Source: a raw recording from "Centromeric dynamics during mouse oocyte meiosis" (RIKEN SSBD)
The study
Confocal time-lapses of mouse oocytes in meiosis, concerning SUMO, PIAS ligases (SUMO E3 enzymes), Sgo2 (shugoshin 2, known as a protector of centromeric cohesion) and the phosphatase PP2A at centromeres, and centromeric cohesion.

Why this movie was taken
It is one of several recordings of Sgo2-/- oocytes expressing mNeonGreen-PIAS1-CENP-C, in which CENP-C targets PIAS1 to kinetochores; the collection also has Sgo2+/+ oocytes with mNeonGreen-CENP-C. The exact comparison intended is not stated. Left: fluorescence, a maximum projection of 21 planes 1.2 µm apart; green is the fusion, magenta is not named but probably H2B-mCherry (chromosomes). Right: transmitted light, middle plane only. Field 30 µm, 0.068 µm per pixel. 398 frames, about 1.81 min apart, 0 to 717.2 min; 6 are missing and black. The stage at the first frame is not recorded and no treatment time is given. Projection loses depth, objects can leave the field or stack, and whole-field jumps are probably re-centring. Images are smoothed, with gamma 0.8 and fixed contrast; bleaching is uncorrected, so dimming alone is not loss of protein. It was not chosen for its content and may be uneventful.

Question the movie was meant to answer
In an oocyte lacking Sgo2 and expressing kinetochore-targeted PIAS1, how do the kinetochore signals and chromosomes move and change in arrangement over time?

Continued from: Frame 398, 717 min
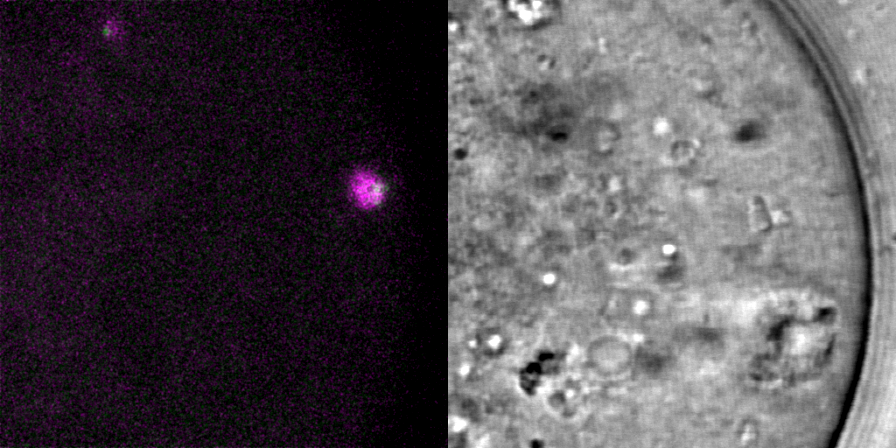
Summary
Chromosomes in a meiotic oocyte align when kinetochores are pulled from both poles, and cohesion decides which partners stay joined. From 0 to about 206 min, bivalents in this oocyte were pulled unevenly in prometaphase or metaphase I. Several jutted from the plate, and pairs were stranded toward one pole at intervals from 23 to about 163 min (briefly toward the other at 76 min), with PIAS1-CENP-C foci still at opposite ends of joined chromatin. The probable poles moved from about 21 to 30 µm apart by 150 min. Alignment improved by 201 min, and homologues separated from about 208 to 210 min with kinetochores leading. The set followed afterwards stayed condensed, rounding up and then opening into a crescent and an L by 273 min.

The first small body broke free at about 289 min and the rest spread widely by 309 min. Many were short rods with PIAS1-CENP-C at one end, probably single chromatids. No lasting plate, second anaphase or nucleus followed through 717 min, so the oocyte probably stayed in a meiosis II-like state. Spindle, cohesin and SUMO were not labelled.

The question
The movie answers the descriptive question partly. PIAS1-CENP-C foci first capped opposite ends of bivalents with unstable alignment (0 to 206 min; the stranded pair is clear at 117 min). They then led the homologues apart (from 210 min), crowded on one condensed set (253 to 276 min), and finally scattered with individual chromosomes (289 min onward; clear at 432 min). This fits premature loss of sister cohesion, as expected without Sgo2 [PMC5612927], but crowding hides when sisters parted. Overlap, re-centring and losses from view prevent complete tracking. Two other Sgo2-/- oocytes with the same fusion also end with scattered chromosomes, whereas one Sgo2+/+ oocyte expressing CENP-C without PIAS1 re-forms a plate after anaphase I. That control differs in both genotype and fusion, so Sgo2 loss still cannot be separated from the effect of tethered PIAS1.

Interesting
1. Chromosomes stayed clustered for over an hour after anaphase I, then dispersed between about 289 and 309 min. Sisters may already have been apart but held together by telophase clumping, which the Sgo2+/+ oocyte also shows, until meiosis II microtubules pulled. Dispersal is clear; its cause is uncertain. Imaging microtubules, with Rec8 staining of oocytes fixed before dispersal, would test this.

2. Bivalents were stranded repeatedly, yet no anaphase was seen until they had rejoined and alignment had improved. In other work, Sgo2 loss slows bi-orientation and also delays checkpoint silencing by about 2 h [PMC3816256], so the wait could reflect poor attachment, slow silencing or both. Confidence is low to moderate, since one oocyte shows only the order. Sgo2+/+ oocytes with the same fusion, Mad2 imaging and checkpoint inhibition would help.

3. One chromatin body stayed near the cortex from about 446 min while its kinetochore side turned inward and back, and a second body kept 10 to 11 µm from it at 618 to 634 min. Retention by cortical cytoplasm, with loose rotation, seems likelier than sustained kinetochore pull. Confidence is moderate for retention and low for mechanism. Actin and microtubule imaging with acute depolymerisation would separate these.

